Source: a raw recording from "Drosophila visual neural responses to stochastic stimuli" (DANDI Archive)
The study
The authors change ion channel expression in single neuron types of the Drosophila motion-detection circuit and ask how the timing of excitatory and inhibitory inputs relates to the speed tuning of motion detection. Direction-selective T4 cells (light edges) receive excitation from Mi1 and Tm3 and inhibition from Mi4 and CT1.

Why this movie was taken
It is one of many recordings, from control flies and flies with RNAi in Mi1, collected to measure visual responses. Here a living female fly has RNAi against the potassium channel slowpoke in Mi1. Two-photon imaging (930 nm) of Mi1 neurons in the optic lobe; one panel, GCaMP6f fluorescence, brighter when calcium rises. Visual stimuli were used, but what was shown during this clip is not stored. Excerpt: raw frames 363-1142 of 11577, 4 averaged per frame, about 0.31 s apart, 0 to 59.69 s from clip start (13 Hz taken as correct; the series header says 3 Hz). Smoothed 1 px, fixed contrast, gamma 0.9, enlarged 2x; scale not recorded. Apparently already motion-corrected, so black margins and jumps are possible; bleaching not corrected. Stripes or uniform flicker are probably stray stimulus light. The picture may be rotated or mirrored. Not chosen for content; may be uneventful.

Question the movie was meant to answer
Does calcium in Mi1 neurons with slowpoke RNAi change over time during the visual session, and if so where and how fast?

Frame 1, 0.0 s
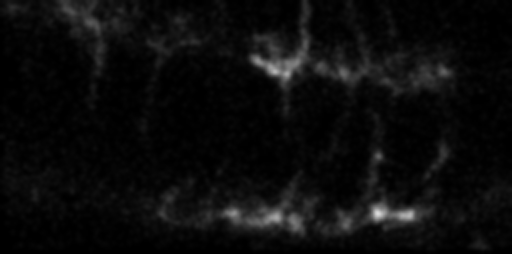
Mi1 neurons are columnar cells of the medulla, one per visual column. In other work, each sends a neurite inward from a cell body near the medulla surface and branches mainly in layers M1, M5 and M9-10. Light increments reduce glutamate release from L1, relieving inhibition so that Mi1 depolarizes, mostly in a graded way. Calcium then enters, and cholinergic output in M10 excites T4 dendrites. Slowpoke encodes the BK potassium channel, which opens with depolarization and calcium and helps the membrane repolarize. Knocking it down might therefore prolong or enlarge Mi1 responses, although this clip has no control fly for comparison.

Here, thin neurites connect two bands of arbors. One neurite enters a forked, bright arbor from outside the field and continues toward the other band, so these are probably M5 and M9-10, though orientation is uncertain. GCaMP6f is strongest in swellings of the probable M9-10 band, which are likely synaptic boutons, and in that forked arbor; a bead along one connecting neurite may be a varicosity. Neighbouring columns are much dimmer. A single frame cannot separate high calcium from more indicator, thicker processes or better focus, so whether any column is responding must come from changes over time.

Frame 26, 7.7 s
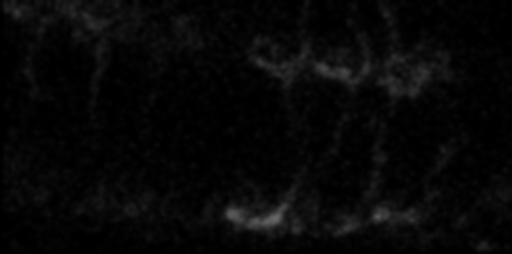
Mi1 calcium rises and falls in part independently between columns, over about one to three seconds. GCaMP6f in the neighbouring M5 arbor roughly doubles by 0.6 s, then both arbor bands drop by 1.2 s. Apart from a brief gain in a pair of joined M9-10 boutons near 2 s, they are low at 2.5 s. The forked arbor then brightens about fivefold, peaks at 4.3-4.6 s and loses more than half of that by 5.2 s, with smaller gains in other M5 arbors. The M9-10 terminal beneath it rises at the same time but stays bright until about 7.1 s and is fading by 7.7 s, while the paired boutons have dimmed by 6.2 s. The forked arbor's initial brightness was therefore not simply a matter of more indicator.

The shared dimming fits a drop in common visual drive. The later divergence fits columns sampling different points in visual space, with L1-driven depolarization opening calcium channels at each terminal. The terminal that outlasts the forked arbor may belong to another column, or may handle calcium separately. Focus drift remains a rival explanation, because some neurites and arbors change outline and a faint neurite appears in a distant column. Stimulus timing is unknown, so neither response duration nor any slowpoke effect can be judged.

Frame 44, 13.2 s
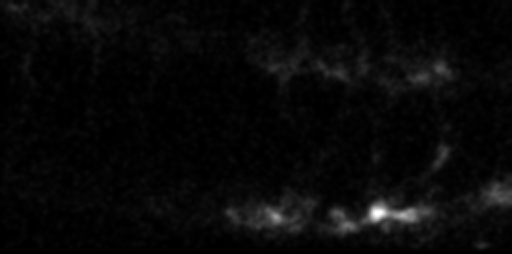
Calcium builds up unevenly over about 3 s in one local group of Mi1 processes while their neighbours follow a different course. GCaMP6f in the paired boutons of the probable M9-10 band changes little until 9.5 s, about doubles by 10.2 s, pauses, reaches roughly four times its earlier level at 12.0 s, and after a dip at 12.9 s is brightest at 13.2 s. The bent neurite leading toward them brightens too, as does a patch of M5 arbor above it at the end, as expected if sustained depolarization spreads along a column and opens calcium channels along its length. A distant neurite and diffuse M9-10 signal on the far side rise modestly until 11.4-12.0 s and then fade. The terminal beneath the forked arbor dims, recovers to a small peak at 11.4 s and dims again, so the columns do not share one time course.

The last step looks like a separate response. From 12.9 s a bouton beyond the pair appears and strengthens, and by 13.2 s the small boutons between the two terminals brighten as well, while the far columns fade. Such local gains fit new visual drive at that end of the field, although a focus shift may add to them. The slow build-up could reflect sustained visual drive or weakened repolarization after slowpoke knockdown; this clip cannot separate them.

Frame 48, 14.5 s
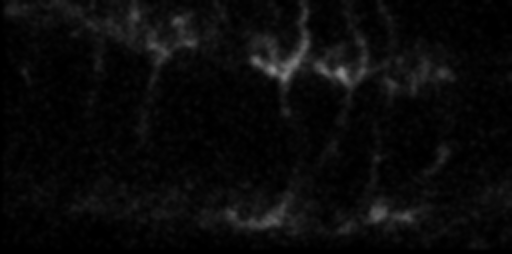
Calcium in Mi1 rises and falls column by column within about a second, and the activity passes across the medulla. The paired M9-10 boutons, their neurites and the nearby M5 arbors brighten together at 13.5 s. At 13.8 s the forked arbor and its neighbour peak as the first M5 group dims, and a more distant column on the far side lights up its M5 arbor and neurite by 14.2 s. An edge or bar crossing visual space could drive successive columns this way, though that is a guess.

Part of the rise may be focus returning, since the arbors and neurites sharpen abruptly at 13.8 s. The fall is more convincing as calcium: the two M5 arbors keep their outlines to 14.5 s while GCaMP6f drops, as expected when calcium entry stops and calcium is cleared. The build-up in the paired boutons thus ends quickly, with no sign of persistent calcium here.

The terminal beneath the forked arbor is already bright at 13.5 s, before the forked and neighbouring arbors have risen much. The neighbour's oblique neurite can be traced toward it at 13.8 s, but this early rise leaves its column uncertain.

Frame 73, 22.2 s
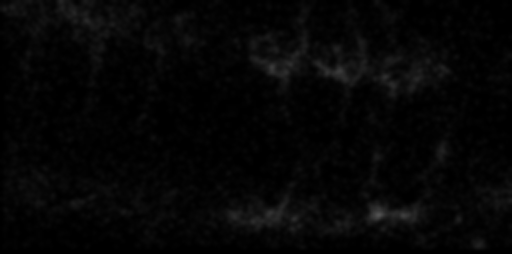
Mi1 calcium continues its passage across the medulla, then falls to a low baseline. By 15.7 s the forked arbor and its neighbour have dropped sharply, as has the distant column that lit up before, while the next column beyond it now brightens in its M5 arbor and descending neurite. This extends the sequence to about 2 s and strengthens the idea of an edge or bar crossing successive receptive fields, though the stimulus remains unknown. By 16.9 s that column has dimmed too.

A separate, local response follows: the paired M9-10 boutons brighten from 18.2 s and peak at 18.5 s, with slight gains in the nearby neurites and M5 arbor, while the forked arbor stays dim. Its restriction to one group argues against a global change in drive or focus. More than half of the rise is lost by 18.8 s and almost all by 19.4 s, so calcium clears within a few tenths of a second, again without obvious persistence despite slowpoke knockdown. No further sweep occurs through 22.2 s. The small rise in several arbors at 22.2 s is too slight to call a response.

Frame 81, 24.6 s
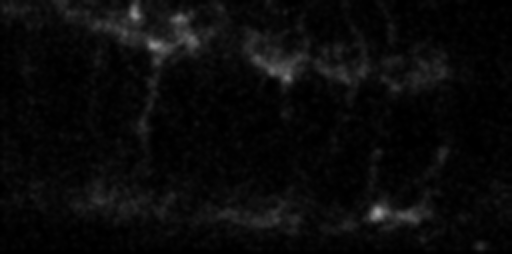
Calcium rises abruptly in one distant Mi1 column after slower, weaker rises at both ends of the field. The paired M9-10 boutons brighten between 22.5 and 23.1 s and stay raised to 24.6 s, while the M5 arbors above them gain only modestly, by 23.4-24.3 s, and have dimmed again at 24.6 s. Diffuse M9-10 signal on the far side and the farthest column's M5 arbor also rise, peak at 23.4-23.7 s and then fade. In the distant column, the M5 branches and descending neurite are barely visible until 24.3 s, then light up together within about 0.3 s. The forked arbor starts to brighten with them.

This fits rapid depolarization opening calcium channels across one cell, probably as light increases in its receptive field. One step cannot establish a moving edge. A focus shift may contribute, although dimming elsewhere argues against a global gain. The distant neurite is lost before M9-10, so its terminal's response is unclear. The boutons' roughly 1.5 s plateau could be continued drive, and need not reflect slowpoke loss.

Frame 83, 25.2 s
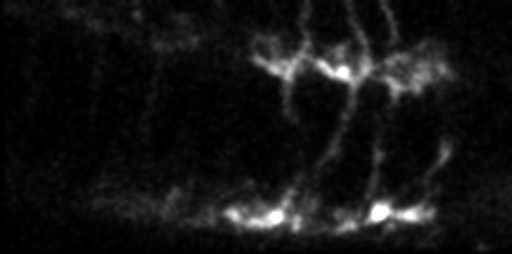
Mi1 calcium now sweeps across the medulla in the opposite order to the passage at 13.5-15.7 s. At 24.9 s the distant column is still near its peak as the forked arbor, its neighbour and the M9-10 terminal beneath them light up. By 25.2 s the distant column has lost about half its signal and the forked arbor is falling, the neighbour stays high, and the last M5 arbor brightens with the paired boutons and their neurites. The response at 24.6 s was thus the start of a reverse sweep.

An edge or bar moving the other way is a likely cause: in other work Mi1 responds to local brightening regardless of direction, and direction selectivity arises in T4. A focus shift explains this poorly, because the forked arbor dims while keeping its outline. The paired boutons dip at 24.9 s before their strong rise, so their earlier plateau had ended; surround inhibition is possible but unproven. The oblique neurite again reaches the terminal beneath the forked arbor, but that terminal rises with both the neighbour and the forked arbor, so its column stays uncertain.

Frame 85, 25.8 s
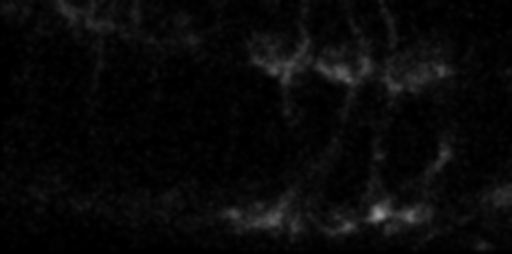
The reverse sweep is finishing: Mi1 calcium collapses in most columns within about 0.6 s, with the latest-recruited group lagging. At 25.5 s the neighbour's M5 arbor, its oblique neurite and the M9-10 terminal beneath the forked arbor have dropped sharply, while the paired boutons and the bent neurite beyond them are still bright; by 25.8 s these have dimmed too. The next terminal past them in M9-10, barely visible before, peaks at 25.5 s and is already fading at 25.8 s, suggesting that the activity moves on one more column.

The arbors keep their outlines as they fade, so calcium clearance explains this better than lost focus. The excitatory drive has probably ended, perhaps as the edge or bar left each receptive field, letting calcium channels close and pumps extrude calcium. The fall is fast enough that GCaMP6f's own decay probably limits it, so again there is no obvious persistence despite slowpoke knockdown, though a modest slowing could go unseen. The M5 arbor of the farthest column, at the opposite end, brightens slightly at 25.8 s, which is too weak to call a response.

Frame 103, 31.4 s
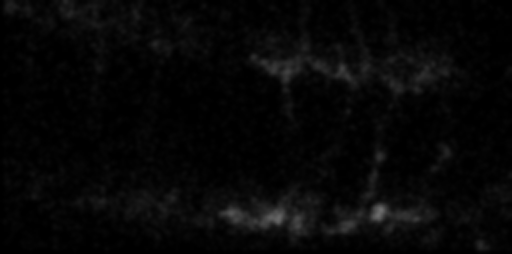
Calcium now rises at the opposite end of the field from where the reverse sweep finished. The farthest column's M5 arbor and descending neurite brighten by 26.8 s and peak at 27.4 s while the central columns dim, so the slight rise at 25.8 s was probably this response's onset. A neurite beyond it and diffuse M9-10 signal below peak at the same time, perhaps from that group's terminals. The paired boutons brighten again, peaking slightly later at 27.7 s, while the terminal beneath the forked arbor is near its lowest. Two separated groups responding almost together fit separate local light increments, or a patterned stimulus, better than one edge.

Calcium then returns to a low level in nearly all columns by 28.6-29.5 s, again without lasting elevation. A weak rise follows at 30.2 s in the small boutons beside the terminal beneath the forked arbor and in the beaded neurite. By 31.4 s both are raised again and that terminal is clearly brighter, with a smaller gain in M5. Calcium entry at release sites could explain that bias. The beaded neurite and small boutons brighten together, so they may belong to one cell, though a focus change may contribute because the oblique neurite stays faint.

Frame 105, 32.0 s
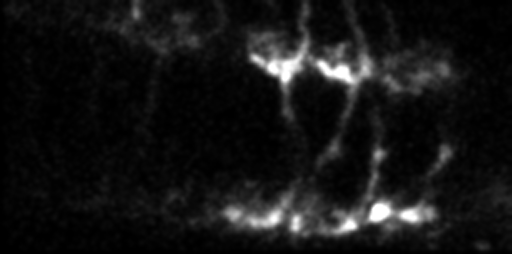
Mi1 calcium sweeps across the medulla again, in the same order as the reverse sweep at 24.3-25.2 s. At 31.7 s the distant column's M5 arbor and descending neurite light up with the forked arbor; by 32.0 s the distant column is fading, the forked arbor stays high, and the neighbour's M5 arbor and oblique neurite rise steeply together with the paired boutons and bent neurite. The farther M5 arbor gains less. An edge or bar crossing successive receptive fields in that direction again fits, with L1 disinhibition depolarizing each cell in turn. Simultaneous dimming of the distant column argues against a global gain, though some sharpening may be focus.

The terminal beneath the forked arbor brightens with that arbor at 31.7 s, while the neighbour and its oblique neurite are still dim. It is therefore not simply the neighbour's output: it may belong at least partly to the forked column, or to a cell whose M5 arbor lies out of focus. Its earlier weak rise at 31.4 s may have been this response's onset.

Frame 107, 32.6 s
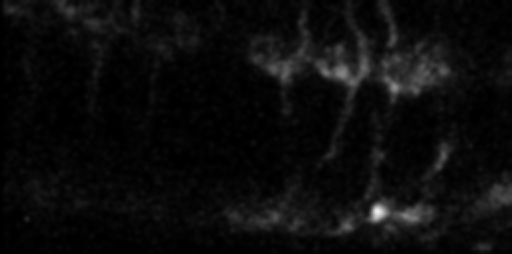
The sweep reaches the last Mi1 columns and calcium then collapses behind it. By 32.3 s the forked arbor has dropped sharply and the neighbour only partly, while the third M5 arbor and its incoming neurite brighten. The terminal beyond the paired boutons is brightest at 32.3 s and only slightly weaker at 32.6 s, when all three M5 arbors have dimmed. The arbors keep their outlines, so ending drive and calcium clearance explain this better than lost focus. The terminal beneath the forked arbor falls with that arbor while the neighbour stays high, which gives some support for assigning it to the forked column.

This closely repeats the 24.3-25.8 s sequence about 7 s later, even to a slight late rise in the farthest opposite column. A repeated stimulus is therefore likely, though two passes cannot prove it.

The terminal beyond the pair keeps the largest share of its signal, as its late recruitment predicts. The paired boutons fall about as fast as the third M5 arbor; the brighter one merely starts from a higher level, so it gives no evidence of a slowpoke effect.

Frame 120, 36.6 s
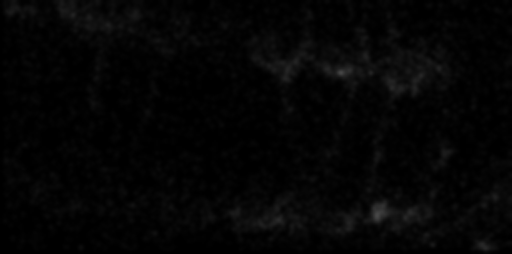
Mi1 calcium rises in the farthest column as the sweep ends, then settles to a low baseline across the medulla. By 33.2 s the central arbors have dropped steeply, while the farthest column's M5 arbor and descending neurite brighten. They are brightest at 33.8 s, together with diffuse M9-10 signal on that side, so the slight rise at 32.6 s was probably this response's onset. The paired boutons recover at 33.8 s too, with smaller gains in the nearby M5 arbors.

The same pairing of far column and boutons followed the previous sweep, although its delay may differ. This strengthens the case for a repeated, patterned stimulus, but a brief shared increase in drive or focus could add to the 33.8 s rise.

Most of this signal is gone by 34.5 s, and no column clearly responds through 36.6 s, as expected if drive ends and calcium is cleared. One paired bouton remains the brightest, perhaps because it holds more indicator or is thicker; it shows no clear persistent calcium attributable to slowpoke knockdown.

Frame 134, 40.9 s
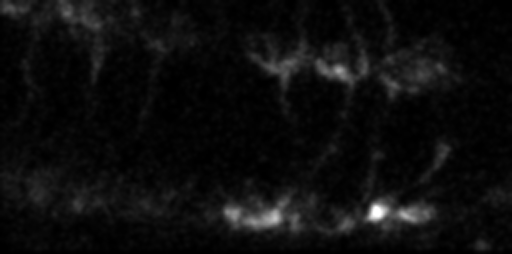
Mi1 calcium first stays at its low baseline, then rises across nearly all visible columns together. Apart from a brief gain in the paired boutons at 37.5 s, no column clearly responds through 38.8 s. At 39.1 s the terminal beneath the forked arbor more or less doubles and the neighbour's M5 arbor gains slightly; the paired boutons climb by 39.7 s, and diffuse M9-10 signal strengthens on the far side. By 40.9 s the far M5 arbors and descending neurites have joined in.

This rise takes about 2 s and shows no clear passage across the medulla, unlike the sweeps. A widespread light increment, or gradually spreading L1 disinhibition, could produce it; a change in the fly's behavioural state is another possibility. The dark background and the nearly unchanged outermost M9-10 spot argue against stray light or a uniform gain, though sharper neurites suggest focus contributes.

M9-10 terminals gain most: at 40.3 s the one beneath the forked arbor is much brighter while that arbor has hardly changed. Calcium entry at release sites could explain this bias, but so could that terminal belonging to another column. Calcium is still high, so its clearance cannot yet be judged.

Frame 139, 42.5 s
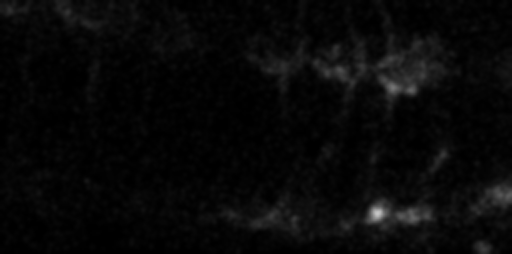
The shared Mi1 calcium rise peaks at 41.2 s and then collapses in all columns, before a new, local response starts at one end of the field. GCaMP6f falls steeply in the M9-10 terminals and central M5 arbors by 41.8 s and is near baseline at 42.2 s. One distant column lags slightly, its descending neurite still bright at 41.5 s. Most arbors keep their outlines, so falling drive and calcium clearance explain this better than lost focus. Even after this broad, roughly 2 s rise, calcium clears within about 1 s, with no obvious persistence despite slowpoke knockdown.

At 42.5 s the third M5 arbor, the paired boutons and the terminal beyond them brighten, while the forked arbor barely changes and the distant columns stay dim. This could begin a sweep in the 13.5-15.7 s direction, but later columns must follow to show it. A thin neurite from the third arbor can be traced toward the brighter paired bouton at 41.2 s. At 42.5 s, however, both boutons rise while the beaded neurite does not, so the boutons probably share a cell that the beaded neurite does not supply.

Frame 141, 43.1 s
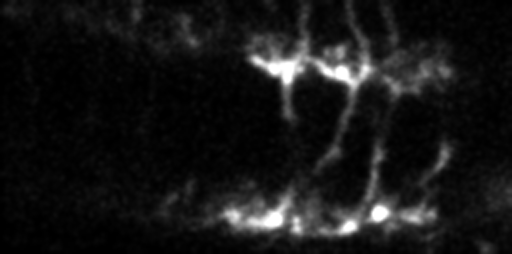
A Mi1 calcium sweep is now under way in the 13.5-15.7 s direction, confirming what the 42.5 s onset only suggested. At 42.8 s the third M5 arbor and the paired boutons with their bent neurite brighten strongly, and the neighbour's arbor and oblique neurite light up within the same 0.3 s. By 43.1 s the third arbor is fading while the forked arbor and its descending neurite rise steeply. A faint signal in the next column beyond may be the sweep's next step.

An edge or bar probably depolarizes successive columns through L1 disinhibition; opposite changes in neighbouring arbors argue against a shared gain or focus change. Both directions drive strong calcium, consistent with direction selectivity arising downstream.

The terminal beneath the forked arbor rises and peaks with that arbor, again favouring the forked column. The small boutons beside it rise earlier. The beaded neurite rises with them and peaks at 43.1 s, when the third arbor is already falling. It therefore probably serves those small boutons, in a column recruited between the third and forked ones, and is not a sign of slower clearance in the third column. The paired boutons fall with the third arbor.

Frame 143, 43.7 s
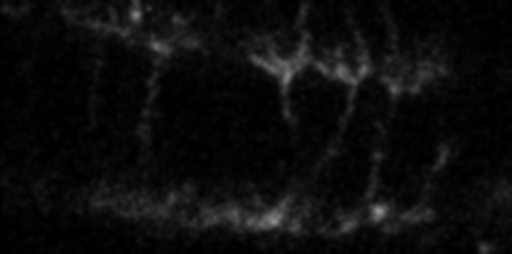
The Mi1 calcium sweep moves on to the distant columns while the central ones clear. At 43.4 s the distant column's M5 arbor and descending neurite light up as the forked arbor and its neighbour fall steeply. By 43.7 s that column is fading, and a very faint neurite appears in the next column beyond, probably the sweep's next step. Diffuse M9-10 signal spreads along the same side, perhaps terminals of these columns lying partly out of focus. Opposite changes in near and far columns again fit an edge or bar crossing successive receptive fields, rather than a focus change.

The central arbors keep their outlines as GCaMP6f drops by roughly two thirds within about 0.6 s, so drive has probably ended and calcium is being cleared. The terminal beneath the forked arbor falls later than the paired boutons, as its later recruitment predicts. The beaded neurite and its small boutons have also dimmed sharply, so no column here shows persistent calcium that would suggest a slowpoke effect.

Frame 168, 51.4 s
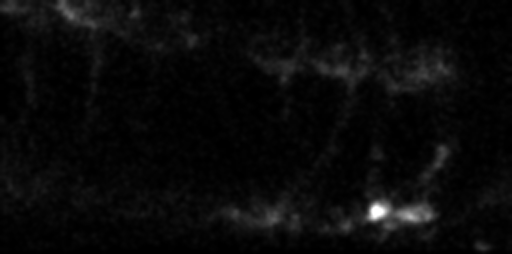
Mi1 calcium takes the sweep's last step, partly clears, then rebuilds in one local group. The farthest column's M5 arbor and descending neurite peak at 44.3 s while the distant column and central arbors have dropped, as expected if an edge or bar has moved into the last receptive field. Its neurite fades by 44.9 s, but that arbor stays somewhat raised to about 45.8 s, and the brighter paired bouton fluctuates above baseline until 47.1 s before reaching its lowest point at 48.3 s.

Both paired boutons and the bent neurite then brighten in two steps, to 49.2 s and, after a dip at 49.8 s, to a peak at 50.8 s several times their low level; they are already dimming at 51.4 s. The build-up thus takes about 2.5 s. The central M5 arbors and the terminal beneath the forked arbor gain only modestly, but the farthest column brightens at 50.8 s at least as much as it did at 44.3 s, so two separated groups are again active together. Sustained or patterned visual drive could explain this, with calcium entry favoured at release sites; weakened repolarization after slowpoke knockdown is possible but untested, and a slow focus shift could add to the rise.

The beaded neurite is fading at 51.1 s while both boutons and the bent neurite remain high, so the bent neurite's cell probably supplies both boutons.

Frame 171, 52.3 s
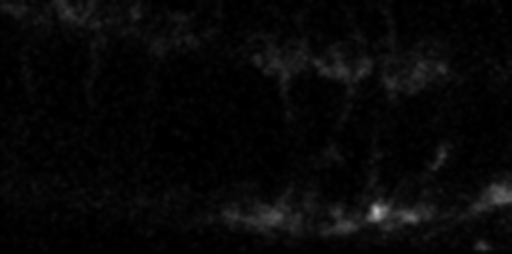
The slow calcium build-up in the paired boutons ends, while the Mi1 terminal beyond them in M9-10 starts to rise. GCaMP6f in both boutons falls by 51.7 s and is much lower by 52.0-52.3 s, and the bent neurite fades with them, as expected if drive ends and calcium is cleared. Even a build-up of about 2.5 s thus largely reverses within little more than 1 s of its peak, with no obvious persistence despite slowpoke knockdown.

The farther terminal appears at 52.0 s and is clearly brighter at 52.3 s, while the central M5 arbors barely gain. A local light increment there could open its calcium channels, perhaps beginning another sweep from that end, but later columns must follow. Focus is a rival, because an incoming neurite also appears above the third M5 arbor and the bent neurite changes outline.

The bent neurite descends to the elongated bouton at 51.7 s, while the beaded one passes close to the brighter bouton at 52.0-52.3 s. Yet the two boutons dim in step with each other and with the bent neurite, as they brightened, so they more probably belong to one cell than to different ones.

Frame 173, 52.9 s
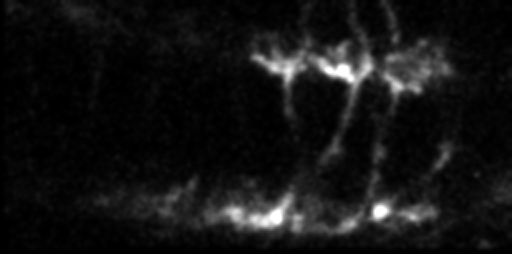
A Mi1 calcium sweep is now clear, running in the same direction as those at 13.5-15.7 s and 42.5-43.7 s. The terminal beyond the paired boutons fades from 52.6 s as those boutons, the bent and beaded neurites and the third M5 arbor brighten. By 52.9 s the elongated bouton is falling, while the neighbour and forked arbor light up steeply with their descending neurites. New M9-10 signal appears farther along, but the distant M5 arbors remain dim. An edge or bar relieving L1 inhibition column by column fits this order; sharper incoming neurites suggest focus adds to the last step.

At 52.6 s the terminal beneath the forked arbor and the small boutons beside it are already bright, while the neighbour and forked arbors have barely risen. Calcium entry at release sites could explain this lead. But the paired boutons rise within about 0.1 s of the bent neurite and the outer part of the third arbor, the group most likely to be one cell, so the lead probably reflects terminals of other, earlier-recruited columns. The oblique neurite lines up with the short process entering the terminal beneath the forked arbor, yet that terminal rises before both candidate arbors, and its column stays unresolved.

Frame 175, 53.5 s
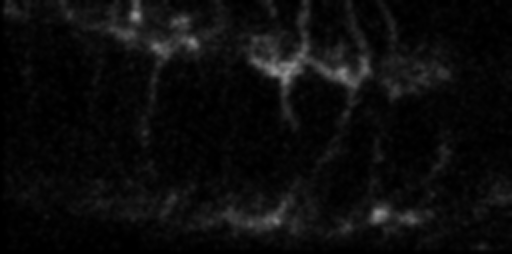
The Mi1 calcium sweep reaches the distant columns while clearing behind, completing the same sequence as at 42.5-43.7 s. At 53.2 s the forked arbor is at its peak, its neighbour is starting to fall and the third arbor is already dim, while the distant column's M5 arbor and descending neurite appear. By 53.5 s the forked and neighbouring arbors have dropped steeply with their outlines intact, the distant arbor is brighter, and an incoming neurite beyond it lights up. Opposite changes in successive columns again fit an edge or bar ending drive in one receptive field and starting it in the next.

The terminal beneath the forked arbor falls early: it is much dimmer at 53.2 s, while that arbor is still bright. It also rose earlier and stayed up about as long as the arbors, roughly 0.6 s, so earlier recruitment explains this better than faster clearance in small boutons, and it argues against a simple forked-column assignment. The central M5 arbors' rapid decline again shows no obvious persistence despite slowpoke knockdown.

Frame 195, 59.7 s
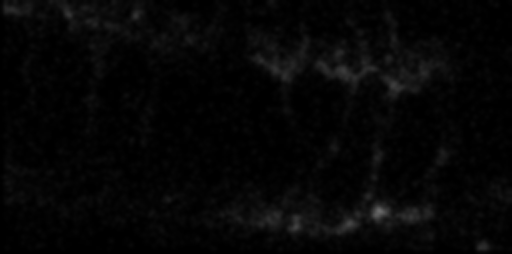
The Mi1 sweep takes its last visible step, and the medulla then settles to a low calcium baseline. At 54.5 s the farthest column's M5 arbor and descending neurite are bright while the previously lit distant column and the central arbors have dropped, as expected if an edge or bar has moved into the last receptive field. The paired boutons are also somewhat raised then, so local drive may persist at the opposite end. By 55.7 s the farthest column has faded too. No sweep follows by 59.7 s. The paired boutons gain briefly at 57.8 s, and the small boutons and the beaded neurite rise slightly together at 58.2-58.8 s; these gains, and the M9-10 signal at 59.7 s, are too weak to call clear responses.

At 59.7 s the beaded neurite can be traced almost continuously from the third M5 arbor toward the brighter bouton. Its calcium follows the small boutons beside it rather than that bouton, so overlapping processes of different cells are likely and the trace does not establish one cell. The bouton's relative brightness at rest probably reflects indicator content or thickness. Across the clip, Mi1 calcium mostly rises and clears column by column within about a second; without controls matched for stimulus, a slowpoke effect remains untested.

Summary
Mi1 neurons carry brightening signals through the medulla, one cell per visual column. In other work, light reduces L1's glutamate release and Mi1 calcium rises, with GABAergic inhibition also needed for ON selectivity [PMC6845231]; Mi1's M10 output excites T4. Here Mi1 calcium rose and fell mostly column by column. It swept from the paired-bouton end toward the distant columns at 12.9-15.7, 42.5-44.3 and 52.0-54.5 s, and in the opposite direction at 24.3-25.8 and 31.7-32.6 s. An edge or bar crossing neighbouring receptive fields probably drove these sweeps, although the stimulus is unknown. Similar strong responses in both directions fit direction selectivity arising downstream, in T4.

Other activity was not sweep-like: a response of the forked arbor and the terminal beneath it (4-7 s), uneven build-ups in the paired boutons (9.8-13.2 and 48.6-50.8 s), a local response at 18.5 s, and a shared rise at 39.1-41.2 s that collapsed within about 1 s. The farthest column and paired boutons, at opposite ends, several times rose nearly together (27.4-27.7, 33.8, 41.2, 50.8 s). Between events calcium returned to a low baseline, as at 59.7 s. Small focus shifts probably altered some neurites' visibility.

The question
Partly answered. Calcium in these Mi1 neurons clearly changes over time, in both M5 arbors and M9-10 terminals. In sweeps, an arbor is above half its peak for about 0.5-0.7 s. Activity passes between the terminal beyond the paired boutons and the distant column in about 0.5-1 s, and in the three sweeps toward the distant side the farthest column follows 0.9-1.5 s later; slower rises take 2-3 s. The distant column is bright at 24.6 s while central arbors are modest; at 32.6 s the far columns are dim after a sweep the same way; at 43.7 s an opposite sweep has reached the distant side. Arbors that dim with outlines intact while others brighten argue against focus or gain alone. Unanswered are what drove each event and whether slowpoke knockdown alters Mi1. A clip from a control fly also shows local rises and falls, with a typical half-decay near 0.6 s against 0.4 s here and 0.5 and 1.0 s in two other knockdown flies. This gives no sign of prolonged calcium here, but stimuli are unmatched and flies few, and GCaMP6f kinetics and 0.31 s sampling could hide modest slowing.

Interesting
1. The terminal beneath the forked arbor sometimes rises before, or outlasts, the M5 arbors above it (5.2-7.1, 40.3, 52.6 s). Calcium entry may be regulated separately at release sites, but another column's output is as likely: in the group best matched as one cell (paired boutons, bent neurite, outer third arbor), M9-10 and M5 rise within about 0.15 s of each other. Confidence in separate regulation is low. Sparse labelling with volumetric imaging of single Mi1 cells, plus voltage imaging, would test it.

2. The paired boutons built up calcium before all three sweeps in one direction (9.8-13.2, 39.4-41.2 and 48.6-50.8 s; the second within the shared rise), and held a weaker plateau before the 24.3 s reverse sweep, but had no comparable build-up before 31.7 s. This could be a gradual stimulus component, spontaneous drive or weaker repolarization. That it happened is moderately certain; its cause is not. Aligning many trials to the stimulus, including darkness, in control and knockdown flies would help.

3. Most visible columns rose together over about 2 s (39.1-41.2 s), without a clear sweep. A widespread light increment or behavioural-state modulation could explain it. The rise is fairly certain, its cause unknown. Recording behaviour and stimulus timing, with a calcium-insensitive reference fluorophore to exclude focus, and blocking octopamine would distinguish these.

